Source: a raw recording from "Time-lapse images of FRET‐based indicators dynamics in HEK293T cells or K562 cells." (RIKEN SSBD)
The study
Clustered protocadherins are cell-surface adhesion proteins involved in neuronal self-recognition. Two separately transfected populations of live human HEK293T cells, one carrying a FRET donor and the other an acceptor on a mouse protocadherin ectodomain, were co-cultured and imaged 24 h after mixing. Acceptor photobleaching tests for binding between cells: donor brightening in the bleached spot would indicate FRET there.

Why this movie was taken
It is one of a set comparing original with optimized linkers and matched with mismatched pairs. Here the pair is mismatched: the donor cell expresses a γB2γA3 chimera (γB2 with EC2-EC3 from γA3) with mTurquoise2 in EC1; the acceptor cell expresses γB2 with Venus in EC5. Both lack the intracellular domain and have optimized linkers. Top panel, cyan: donor (405 nm excitation). Bottom, yellow: acceptor excited directly at 515 nm, not a FRET channel. Both show the same 27.6 x 7.2 µm field. Confocal, 60x, one plane; 60 frames about 1.05 s apart, 0 to 61.7 s. Between frames 10 (9.4 s) and 11 (10.5 s), a 515 nm pulse was aimed at an undrawn 2.8 µm circle, about 82% from the left and 46% from the top of each panel. Lightly smoothed, enlarged 3x, fixed contrast per channel, no drift or fading correction.

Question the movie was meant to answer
How do donor and acceptor signals at the contact behave before and after the pulse, inside and outside the targeted circle?

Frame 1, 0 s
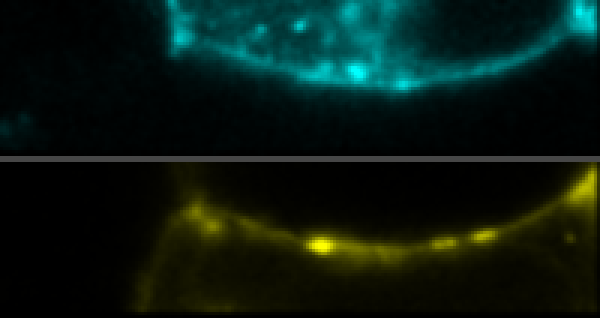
Two HEK293T cells meet along a curved border nearly 20 µm long. The donor cell displays the γB2γA3 chimera with mTurquoise2, and its neighbour displays γB2 with Venus. Protocadherins on facing membranes normally bind head to tail through EC1-EC4, which should bring a donor in EC1 close to an acceptor in EC5. EC2 and EC3 largely set the specificity, so this mismatched pair is expected to bind poorly. Without binding, the fluorophores should rarely come within FRET range (below about 10 nm), and destroying Venus should not brighten the donor.

Before the pulse, both proteins are at the apposed surfaces: mTurquoise2 and Venus trace nearly the same arc. The donor cell also holds inner puncta and diffuse signal, probably protein in the secretory or endosomal pathway, around a dark area that may be the nucleus. Venus forms several bright patches along the border, but the brightest donor spots mostly lie elsewhere, so there is little sign of the two proteins gathering together, although both are bright near the ends of the contact. The target covers one Venus patch, facing a fairly even stretch of donor membrane. Overlap at this resolution shows that the cells are close, not that the proteins are bound.

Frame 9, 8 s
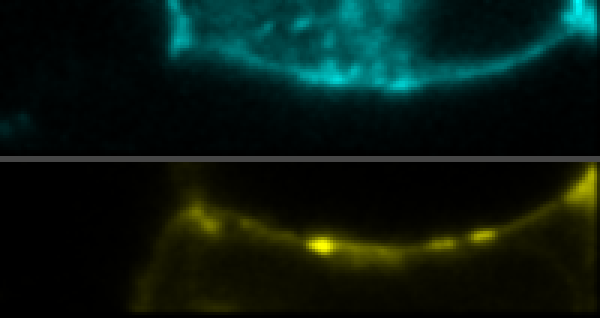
Before the pulse, the contact itself holds steady while both cells move cargo behind it. A bright mTurquoise2 spot just inside the donor border keeps nearly the same place for about 5 s while weakening, then stretches toward the membrane at about 6 s. By 8 s its brighter part lies against the border, about 0.9 µm along the contact from where it began. The spot is probably a vesicle or other compartment carrying the chimera that slid along the cell edge, with part of it leaving the focal plane. Fusion with the membrane is possible, but one plane cannot show it. Other inner donor puncta also move or fade, and in the acceptor cell a small Venus punctum near the contact's end wanders by up to about 0.7 µm.

The Venus patches on the border, by contrast, stay in place, including the targeted one, so γB2 there is probably held in a stable cluster or membrane fold. The facing donor membrane remains even and does not form a matching patch. Donor brightness can therefore change through trafficking alone, without FRET, but the targeted stretch offers a fairly quiet baseline for the pulse.

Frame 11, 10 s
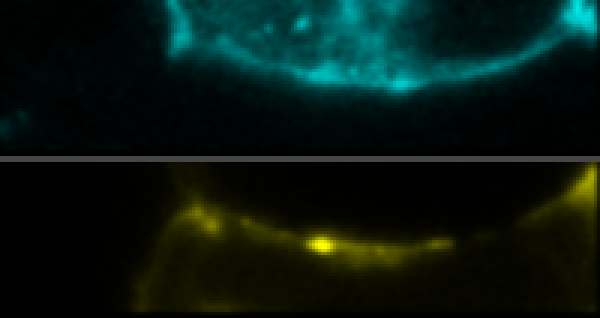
The pulse has destroyed about nine tenths of the Venus signal on the targeted stretch, so γB2 is probably still there but dark. Between 9 and 10 s the targeted patch and the thin membrane beside it drop to a faint remnant, leaving a gap of about 3.5 µm. The loss also reaches beyond the circle: the neighbouring patch survives but loses about a third of its peak brightness, most on the side facing the target, and the border toward the contact's end loses about a fifth. Stray bleaching light, or γB2 passing through the beam during the pulse, could explain this. The more distant Venus patches barely change and keep their places, which rules out the cell pulling away or a general focus shift.

The facing donor membrane is intact and shows no distinct bright segment matching the gap. It is only about 3% brighter than just before the pulse and within its earlier range, and other quiet stretches of the donor border vary by as much. There is therefore no clear sign of FRET here, as expected for poor binding, though a gain of a few percent could be missed. Inside the donor cell, puncta keep shifting and changing brightness.

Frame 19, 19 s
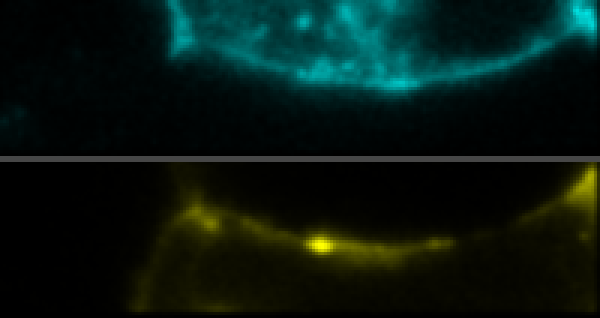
ΓB2 is returning to the bleached stretch very slowly. About 9 s after the pulse the former patch is as dark as at first, and only the edges of the gap have softened slightly, chiefly in the thin membrane toward the contact's end. Freely diffusing membrane protein would probably have blurred a gap this narrow by now, so much of the γB2 here may be confined, or the supply of bright γB2 nearby may be small. The surviving patch beside the gap has dimmed a little further, perhaps through exchange with bleached molecules or imaging fading.

The donor membrane facing the gap shows no lasting brightening and is, if anything, slightly dimmer by 19 s. This still fits little or no FRET, although fading could hide a small gain.

The donor cell meanwhile brings chimera to the border near the target. A bright mTurquoise2 punctum appears near the contact's end at 14 s, lies about 0.8 µm closer to the target at 15 s and is no longer distinct at 16 s. From about 17 s the adjoining border, roughly 0.3 to 1.3 µm outside the target, is some 10-15% brighter. A vesicle flattening against or fusing with the membrane could do this, but so could one lying just out of focus. Near mid-contact, cargo inside the border resolves into separate puncta.

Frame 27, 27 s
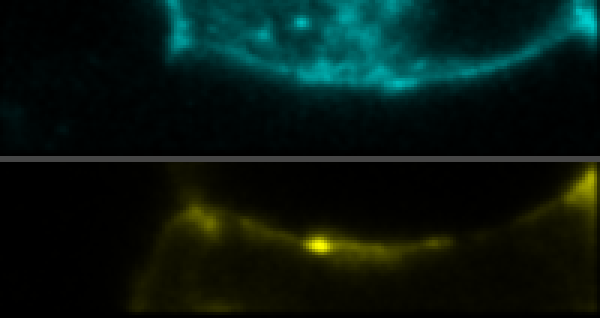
The bleached stretch of γB2 remains largely unfilled about 17 s after the pulse. The former patch shows no return at all, while the thin membrane toward the contact's end is a little brighter than just after the pulse, so a small mobile share of γB2 may be creeping in from that side. The patch beside the gap keeps its place while dimming, about as expected from imaging fading. This strengthens the earlier case for slow exchange, through confined γB2 or a small bright supply nearby.

The facing donor membrane shows no sustained gain. One spot just inside the target's edge brightens at about 23 s and then fades; such a late, brief change suggests passing cargo or noise rather than FRET loss. The border just outside the target that had brightened returns to its earlier level by about 22 s, so that chimera spread away or left the plane.

Both cells are trafficking protein away from the target. In the acceptor cell, a small Venus punctum near the contact's end moves roughly 1 µm deeper between 19 and 24 s, then disappears, probably a γB2-carrying vesicle leaving the plane. In the donor cell, an inner mTurquoise2 punctum brightens at about 22 s and later dims, while cargo near mid-contact keeps rearranging behind a stable border.

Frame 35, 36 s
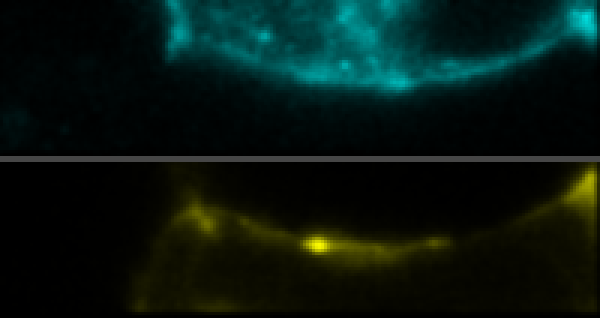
ΓB2 is returning to only part of the bleached stretch about 26 s after the pulse. The thin membrane toward the contact's end has risen from about a tenth to about a sixth of its original Venus signal, so some γB2 is mobile and probably spreads in along the border. The former patch stays dark, so its γB2 is exchanging little or not at all. The Venus patch beside the gap and other patches far from the target keep their places while dimming by similar proportions, so imaging fading can explain most of that loss without exchange with bleached molecules.

The donor membrane facing the gap stays smooth and does not brighten, which continues to fit little or no binding by this mismatched pair. Just outside the target, an mTurquoise2 punctum stands out inside the border at 32 s and lies roughly 0.7 µm closer to the target by 35 s. It is probably a vesicle carrying chimera along the membrane, and could mimic a donor gain if it entered the circle. Deeper in the donor cell, a long-visible punctum is gone by 34 s, while one near mid-contact, seen on and off since 28 s, is clearest at about 36 s, probably as cargo crosses the focal plane.

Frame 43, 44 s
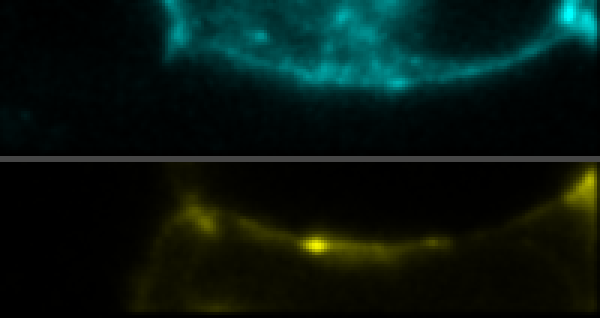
The donor cell is moving chimera around next to the bleached stretch, but the membrane facing it still shows no sustained mTurquoise2 gain about 34 s after the pulse. The strongest donor brightening is at the contact's end, where the signal resolves into two bright spots between about 40 and 44 s. This lies roughly 2 µm outside the target and comes far too late for FRET release, so protein delivery, membrane folding or a small focal shift is more likely.

The punctum that had approached the target never enters it. It stalls at about 36 s, roughly 0.6 µm outside the edge, then turns back and can be followed, dimmer, to about 1.6 µm farther away by 44 s. A vesicle that reverses without losing its signal was probably carried on a track and did not deliver its cargo here. The punctum near mid-contact, distinct at 36 s, is lost by about 38 s.

γB2 gains no further ground in the gap: the former patch remains dark and the thin membrane toward the contact's end stays only faintly refilled. The neighbouring patches stay in place, which continues to favour slow exchange or a small bright supply.

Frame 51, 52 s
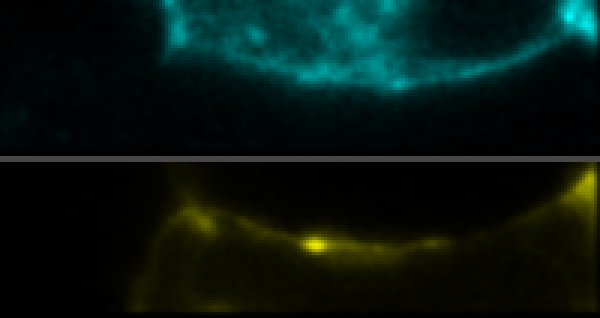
The contact is now close to a steady state, and most of the bleached γB2 has still not been replaced about 42 s after the pulse. The former patch is as dark as it was just after the pulse, while the thin membrane toward the contact's end keeps its faint, partial refill. The patch beside the gap stays anchored while dimming slightly. The facing chimera shows no sustained mTurquoise2 gain, so this mismatched pair still gives no visible sign of binding, although a small gain offset by fading cannot be excluded.

The donor cell continues to move cargo outside the target. The punctum that was leaving the bleached area lies about 0.7 µm farther away and deeper in the cell by 45 s, then is lost by 47 s, as expected for a vesicle leaving the plane. By contrast, a bright donor spot on the border near mid-contact, roughly 3 µm outside the target, holds its position while its brightness fluctuates. It is probably a chimera cluster, a membrane fold or a docked compartment. No equally bright Venus patch matches it, so FRET-related binding is not needed to explain it.

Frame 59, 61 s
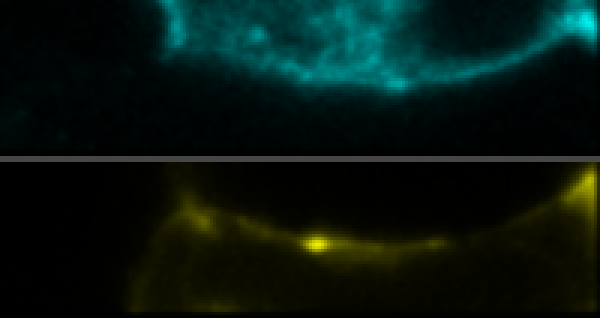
The mismatched pair reaches the end of the recording with no visible sign of binding. About 51 s after the pulse, the chimera facing the bleached stretch still forms a smooth line with no lasting mTurquoise2 gain; its signal has fallen by about a sixth since the start, much as on the rest of the contact. γB2 has not returned to the former patch, and it has only partly refilled the thin membrane toward the contact's end. The patch beside the gap holds its place and dims slightly. Together these fit a mostly confined pool of γB2 with a small mobile share.

The donor cell keeps moving chimera well away from the target. A small mTurquoise2 punctum becomes distinct by 58 s, roughly 1.5 µm from a longer-lasting one, stays for about 2 s and is gone by 61 s, probably a vesicle crossing the focal plane. The donor spot on the border near mid-contact stays put, as expected for an anchored cluster, fold or docked compartment.

Weak binding, or a small gain masked by fading, remains possible.

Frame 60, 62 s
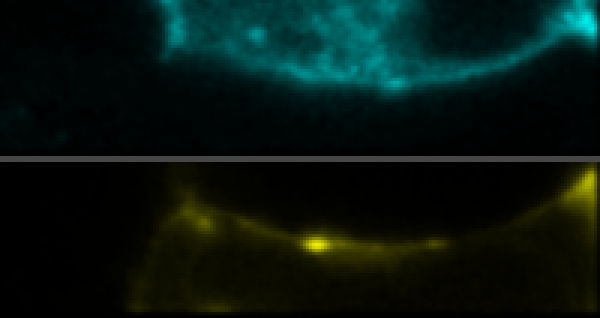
The contact did not visibly change in this last second, so the system ends as it stood: about 51 s after the pulse, the former γB2 patch is still dark, the thin membrane toward the contact's end is only partly refilled, and the chimera facing the gap remains a smooth mTurquoise2 line with no lasting gain. The surviving Venus patch beside the gap and the brighter one farther along the border keep their places, which fits γB2 held in stable clusters or folds.

Only the donor cell's interior differs slightly. Its patchy mTurquoise2 signal behind mid-contact, outside the target, is redistributed from one frame to the next, which could be chimera-carrying compartments shifting or simply noise. The donor spot on the border there stays essentially in place. Nothing here points to binding by the mismatched pair, but the absence of a visible gain does not exclude weak FRET.

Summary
Clustered protocadherins bind across a contact through EC1-EC4, with EC2 and EC3 largely setting partner choice (PMC5001838). The donor cell's γB2γA3 chimera and the acceptor cell's γB2 share a curved border but are expected to bind poorly.

From 0 to 9 s, the border held steady. Venus patches stayed anchored, while an mTurquoise2 spot slid along the inside of the donor border and other puncta moved or faded. By 10 s the pulse had darkened γB2 over about 3.5 µm of membrane, and the facing chimera showed no lasting gain. From then to 62 s the targeted patch stayed dark, while the thin membrane toward the contact's end rose from about a tenth to a sixth of its original Venus signal, mostly by 36 s. The patch beside the gap lost about a third of its peak at the pulse, then dimmed with the rest of the border.

Meanwhile the donor cell kept trafficking cargo. A punctum near the contact's end at 14-15 s was followed by a brief brightening of the border just outside the target, at about 17-21 s. Another approached the target's edge at 32-35 s, stalled about 0.6 µm outside and moved back by 45 s. Donor signal at the contact's end rose at 40-44 s.

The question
Inside the circle, Venus fell by about 90% between 9.4 and 10.5 s and stayed low to 61.7 s. The facing mTurquoise2 averaged only 2-3% more in the five frames after the pulse than in the five before, while the donor border elsewhere fell by about 2-3% on average. Swings this large also occur at untargeted places and later times, so it is not a clear gain. By the end it had fading similar to the rest of the contact. Outside, Venus dropped by a fifth to a third right beside the gap but hardly at all farther away, then faded gradually. Donor signal fluctuated at mid-contact and the contact's end, unrelated to the pulse.

The movie answers well for strong binding: the Venus loss is clear and there is no strong FRET. Matched pairs in the same set show what that looks like: with similar bleaching, the facing donor jumps by about 20-50% in one frame and stays up (three contacts, two of γB2 and one of the chimera). It does not exclude a gain of up to about 5%. Two other contacts of this mismatched pair show early gains of about 3-9%, so a weak interaction is worth testing. The chimera keeps γB2's EC1 and EC4, and EC1-EC4 contacts add affinity with little selectivity (PMC5001838), although natural mismatched isoforms showed no detectable binding (PMC8901172). More contacts, and a mock pulse without bleaching, would settle it.

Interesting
First, bleached γB2 was mostly not replaced in 51 s, although it lacks its intracellular domain, yet its mobility was uneven: none returned to the patch while a little entered the thin membrane beside it. Cis interactions through the ectodomain, trapping in membrane folds, or a small bright supply could explain this. A related protocadherin without its intracellular domain does form ordered arrays at matched contacts (PMC11830823). The slow refilling is fairly certain, the cause is not. Matched contacts refilled as little or less, and another mismatched contact somewhat more, so binding to the chimera is not needed for slow exchange. Longer FRAP at contacts and free membrane, with cis-interface mutants, would test it.

Second, γB2 formed lasting Venus patches without matching donor patches, so trans binding to this chimera is unlikely to be what gathers them. They could be cis clusters, folds or docked compartments. I am moderately confident of the mismatch but unsure of its cause. A membrane dye, z-stacks and electron microscopy would separate these.

Third, some puncta shifted about 0.7-0.8 µm between successive frames, a rate compatible with motor-driven transport, and one reversed beside the target. This is tentative, because one plane cannot confirm that each is the same vesicle. Faster volumetric tracking with Rab markers and nocodazole would test it, and pH-sensitive tags would show whether vesicles deliver chimera to the contact.

